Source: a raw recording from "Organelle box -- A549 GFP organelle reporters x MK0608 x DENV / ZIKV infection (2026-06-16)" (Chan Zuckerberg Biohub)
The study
Live human A549 lung adenocarcinoma cells carrying a GFP organelle marker and an mCherry virus reporter are filmed with or without dengue or Zika virus, and with MK-0608 (an inhibitor of viral genome replication) or its solvent DMSO. The collection allows organelles and reporter to be compared across these conditions.

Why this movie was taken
It is one of several fields of well A1, the uninfected, DMSO (vehicle) control; fields may overlap. Top left: GFP-SEC61B, an endoplasmic reticulum marker (maximum projection, possibly not the cells' whole depth). Top right: label-free phase, one plane. Bottom left: mCherry pAL40, a dengue infection sensor; from general knowledge, such sensors are ER-anchored and move into the nucleus once cut by the viral protease. Bottom right: merge, GFP green, mCherry magenta. Spinning-disk confocal, 0.353 µm per pixel. Only 4 frames, 0, 6, 12 and 18 h after the first, so cells may move, divide or detach unseen between frames. Contrast is fixed, with gamma 0.7; the brightest parts can saturate. Bleaching, drift and focus are uncorrected. The field was not chosen for what it shows and may be uneventful.

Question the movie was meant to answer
Without virus or drug, how do the cells, the ER marker and the sensor look, and does anything change over 18 h?

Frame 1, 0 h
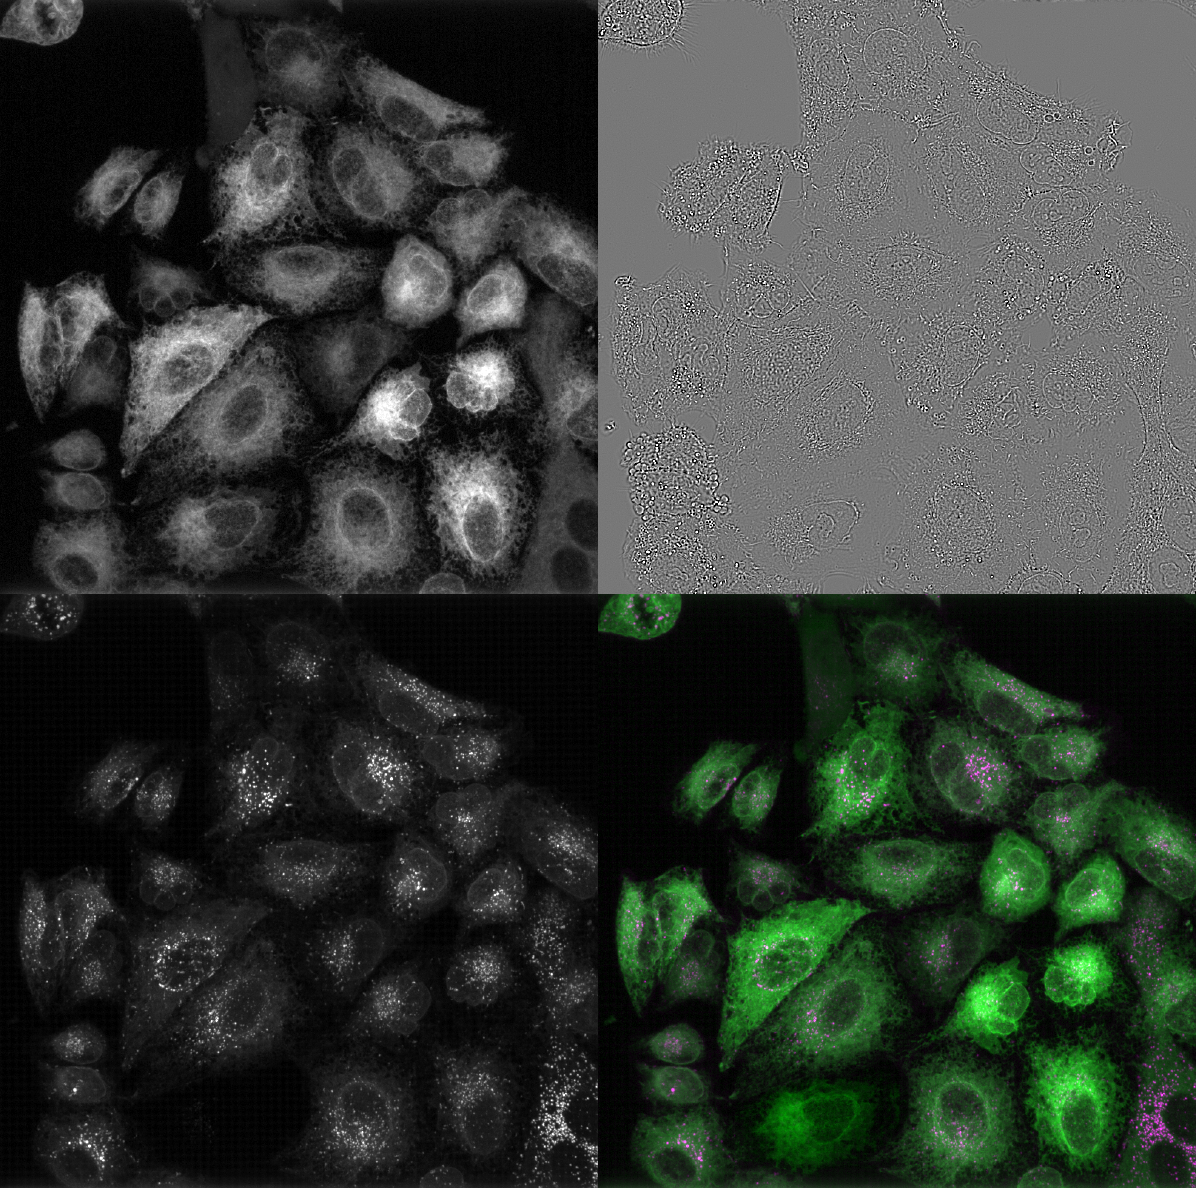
These A549 lung cells carry two ER-targeted proteins. GFP-SEC61B is a subunit of the translocon, the channel that threads new proteins into the ER, so it outlines the whole membrane system: nuclear envelope, dense perinuclear ER and peripheral tubules. Dengue and Zika replicate on this membrane. Sensors of pAL40's type are generally held at the ER until the viral protease cuts them and the fluorescent fragment enters the nucleus (a similar sensor is described in PMC9640912). With no virus and only DMSO here, the series tests how stable both are at rest.

Most cells are spread and interphase, with a continuous ER that thins into a lacy network at the edges. Nuclei show only a faint mCherry haze, about as strong as the cytoplasm between puncta, so the sensor looks uncut. It marks ER and nuclear envelopes weakly and gathers mostly in juxtanuclear puncta, probably lysosomes, where mCherry resists degradation; aggregates are also possible.

The population is already cycling. A rounded cell at the upper left corner, edged by retraction fibres, has a pocket free of SEC61B and ringed by puncta, as expected in mitosis. Two small neighbours at left, mirror images with blebbed surfaces, are probably recent daughters, though stress is possible.

Expression is uneven: one cell near the bottom has ER signal but almost no sensor. A large cell at the right edge has diffuse GFP and coarse puncta but no clear nuclear rim in either channel, so its puncta could be autofluorescent. Several nuclei are lobed or multiple, perhaps from earlier faulty divisions.

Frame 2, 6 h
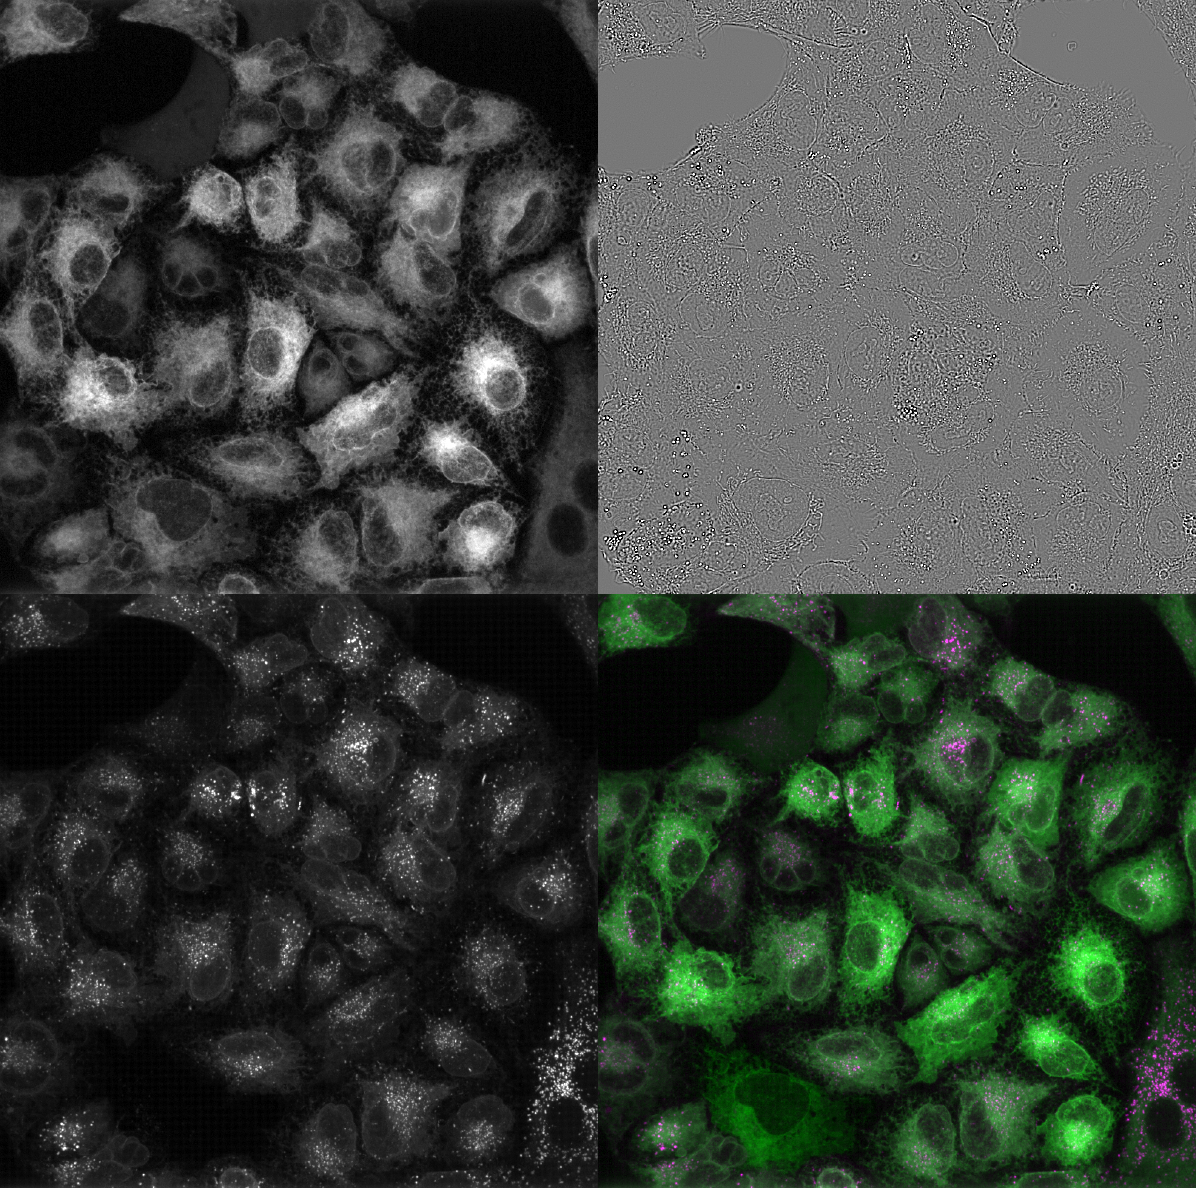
The cells have kept rearranging and the sheet has grown more crowded: cells now fill the left side and much of the top, and cell-free area has fallen from about 19% to 8% of the field. Both crawling and division probably contribute. Where one cell with unusually dim SEC61B lay at the centre, two small, equally dim cells now sit side by side, with small nuclei and blebs along their outer edges, so that cell has probably divided unseen.

A few distinctive cells can be followed with fair confidence. The sensor-poor cell near the bottom still has ER signal without mCherry, suggesting a stable expression difference; its nuclear outline has roughly doubled, from about 300 to 600 µm², perhaps by growth before division or by flattening. The cell with a petal-like nucleus persists at left, which fits a lasting nuclear abnormality better than imminent death. The puncta-rich cell at the right edge also remains.

Nuclei still show only a faint mCherry haze, so there is no sign of sensor cleavage. The ER remains reticular, and puncta remain mostly juxtanuclear. Two small, similarly bright cells near the top carry large mCherry deposits along their facing edges, possibly clustered lysosomes or aggregates. Their matched size and mirrored arrangement would suit recent daughters, but their origin is unclear.

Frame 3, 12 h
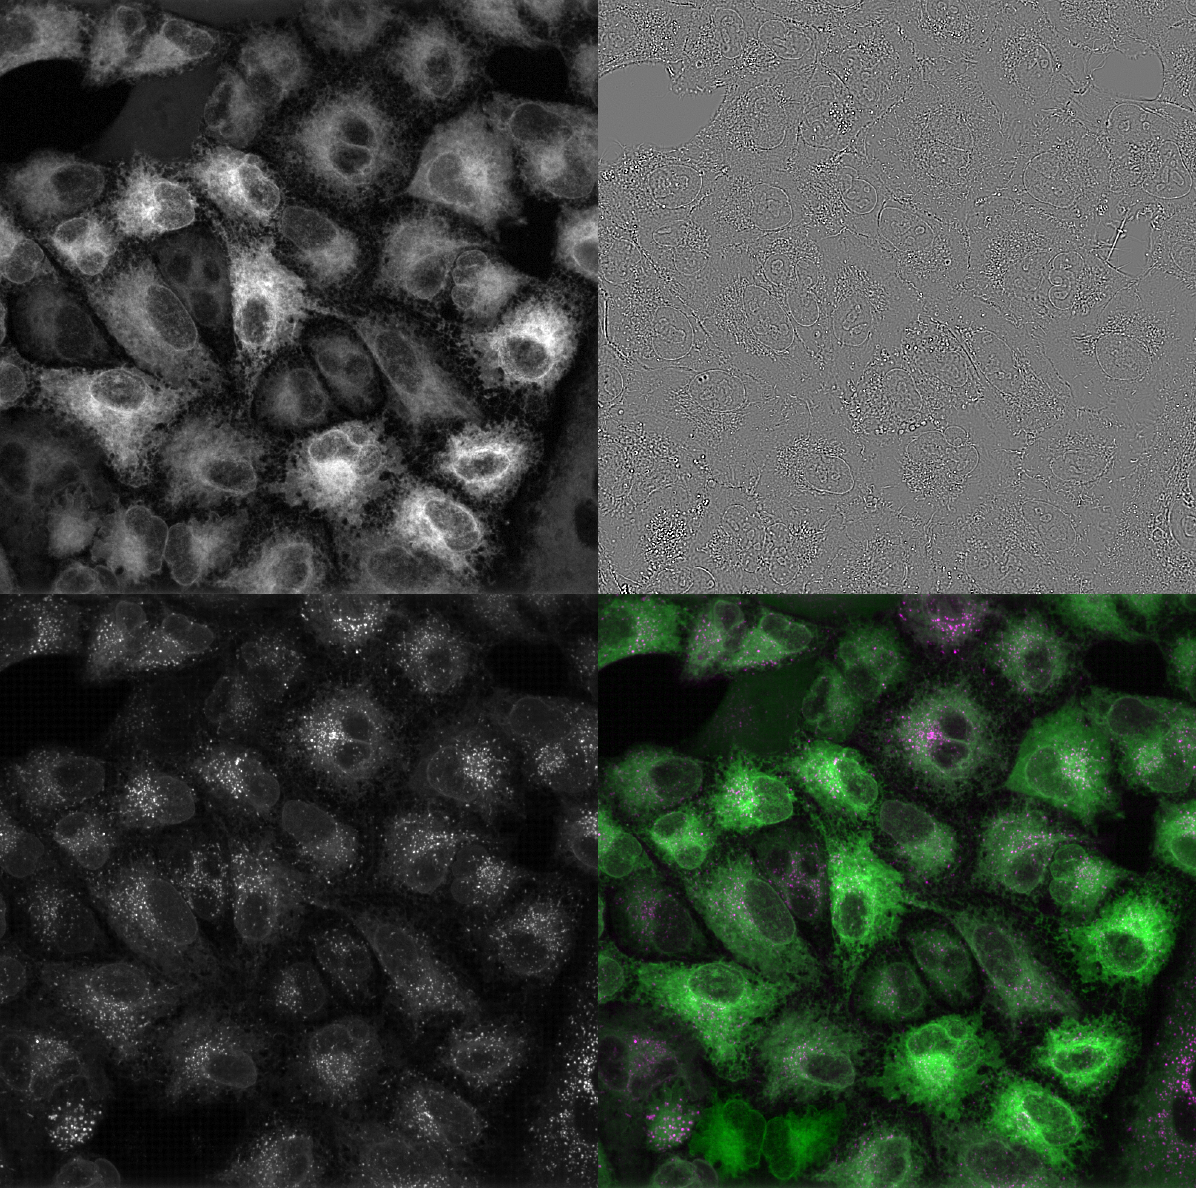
The cells have probably gone through a further division near the bottom, where two adjacent, smaller sensor-poor cells now occupy the single cell's place. Both have ER marker but almost no mCherry, a combination not evident elsewhere in this field. Mitosis itself fell between frames, but each nuclear outline is now only about 200 µm², against about 600 µm² in the single cell at 6 h, and the shared phenotype suggests that low sensor expression is inherited. The nuclear enlargement at 6 h may therefore have been preparation for division.

The small, dim central pair has spread, each cell now covering more area as expected of daughters flattening after division. The gap at upper right has narrowed, leaving about 2.5% of the field without cells.

Abnormal nuclei persist rather than appear. A puncta-rich cell near the top contains two nuclear profiles, and is probably the cell there that already showed two at 0 and 6 h. The dim cell with the petal-like nucleus has spread and probably shows three separate nuclei, favouring multinucleation over deep lobing there.

The large facing mCherry deposits are no longer recognisable, so they were not a lasting feature here; dispersal, clearance or loss are all possible. Otherwise puncta remain mostly juxtanuclear, the ER reticular and nuclei only faintly hazy for mCherry, again giving no sign of sensor cleavage.

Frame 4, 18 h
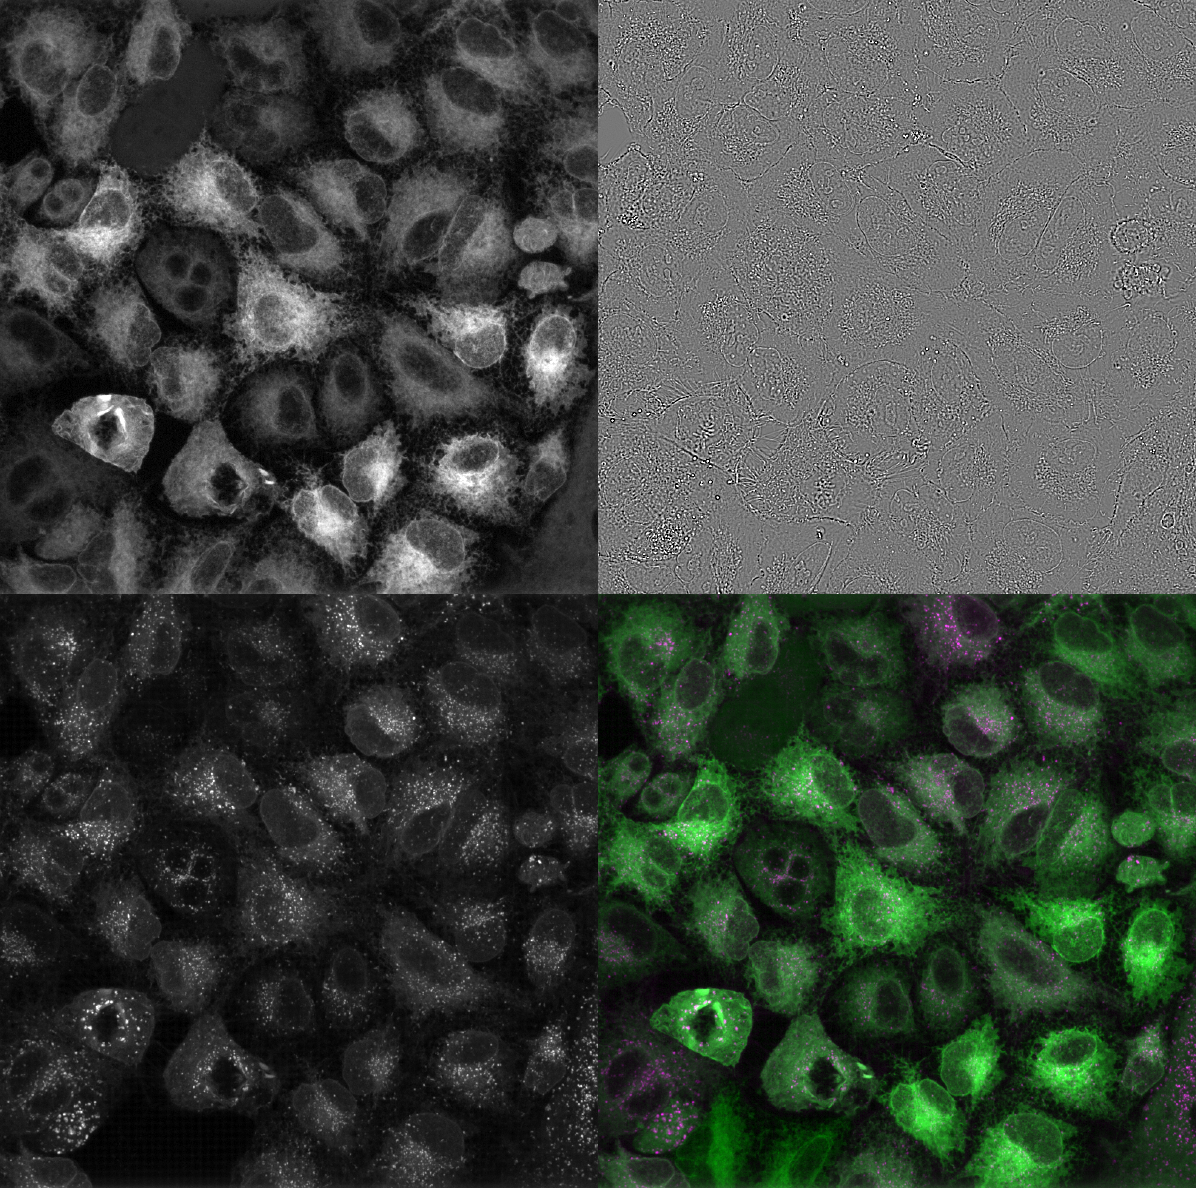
The strongest new event is mitosis in two neighbouring cells at lower left. Each has lost its lacy ER edges and nuclear rim and has a ragged pocket free of SEC61B and sensor, ringed by mCherry puncta. Inside each pocket, phase shows short finger-like bodies lined up in a band, most simply condensed chromosomes gathering on a plate, and fine fibres extend from the cell margins as cells pull in. In other human cells GFP-Sec61β is likewise absent from a spindle-sized exclusion zone, with ER packed densely around it (PMC9066052). Intense SEC61B bars in or beside these cells also carry some mCherry, so they may be stacked ER membrane. Neither cell is fully rounded, so an abnormal division remains possible.

Two small, paired cells at the upper left, with small round nuclei, are probably recent daughters. Two small rounded neighbours at the right edge, one blebbing, could be daughters or dying cells.

The sensor-poor pair persists, now elongated and still nearly mCherry-free, supporting inherited low expression. The dim cell left of centre, probably the petal-nucleus cell seen from the start, has three nuclear profiles with puncta between them, so a multinucleate cell can survive 18 h without virus.

The sheet has closed almost all its gaps. Interphase ER remains reticular and nuclear mCherry stays at its faint starting level: the baseline shows turnover and division, but no sign of sensor cleavage.

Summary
SEC61B, part of the channel that feeds new proteins into the ER, marks the membrane on which dengue and Zika replicate. The sensor labels nuclear envelopes and ER faintly and collects mostly in juxtanuclear puncta, probably lysosomes or aggregates. At 0 h most A549 cells are spread, with dense perinuclear ER, lacy edges and only a faint mCherry haze over nuclei; one rounded cell already has the ER-free pocket of mitosis. The sheet then fills in, cell-free area falling from about 19% to 8%, 2.5% and 0.2%. A dim central cell is probably replaced by two daughters by 6 h, and a sensor-poor cell near the bottom by two by 12 h; both pairs are still there at 18 h. Two bright mCherry deposits on facing cells are seen only at 6 h. At 18 h two lower-left neighbours have ER-free pockets holding a band of chromosome-like bodies, most probably mitosis. Two small rounded cells at the right edge may be daughters or dying. Interphase ER remains reticular throughout.

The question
The movie answers this largely. All four frames show the resting appearance: reticular ER in most cells, and a sensor that is weak on membranes and concentrated in puncta. Nuclear mCherry stays at its faint starting level and no frame shows the bright nuclear fill expected after cleavage. That absence is informative: in a dengue-infected DMSO field of the same collection, most nuclei are brightly filled by 12 h. In a similar published sensor, mock-infected cells also showed no nuclear increase (PMC9640912). What changes is the sheet, which crowds through division and probably migration. Puncta, uneven expression, multiple nuclei and mitotic ER clearing therefore belong to the uninfected background. One field at six-hour spacing cannot give rates or exclude brief changes. Without solvent-free cells, it cannot prove that DMSO is harmless.

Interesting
First, the sensor-poor cell and its probable daughters keep ER marker with almost no mCherry (0–18 h). Such a lineage may have lost or silenced the sensor and would read falsely negative if infected. I am confident of the low signal, moderately of the lineage. Frequent imaging and PCR of sorted mCherry-low cells would test it.

Second, cells with two or three nuclear profiles are present from 0 h, and one dim cell with three can probably be followed to 18 h as its nuclei separate and puncta come to lie between them. Failed cytokinesis is a likely origin, but it would predate the movie. A DNA dye, z-stacks and continuous imaging would test it.

Third, the two mitotic neighbours at 18 h have intense SEC61B bars in or beside them. ER stacked by mitotic packing or by SEC61B overexpression is my guess, since the bars also carry some sensor; trapped debris is not excluded. A chromatin dye, short intervals and correlative electron microscopy would decide.

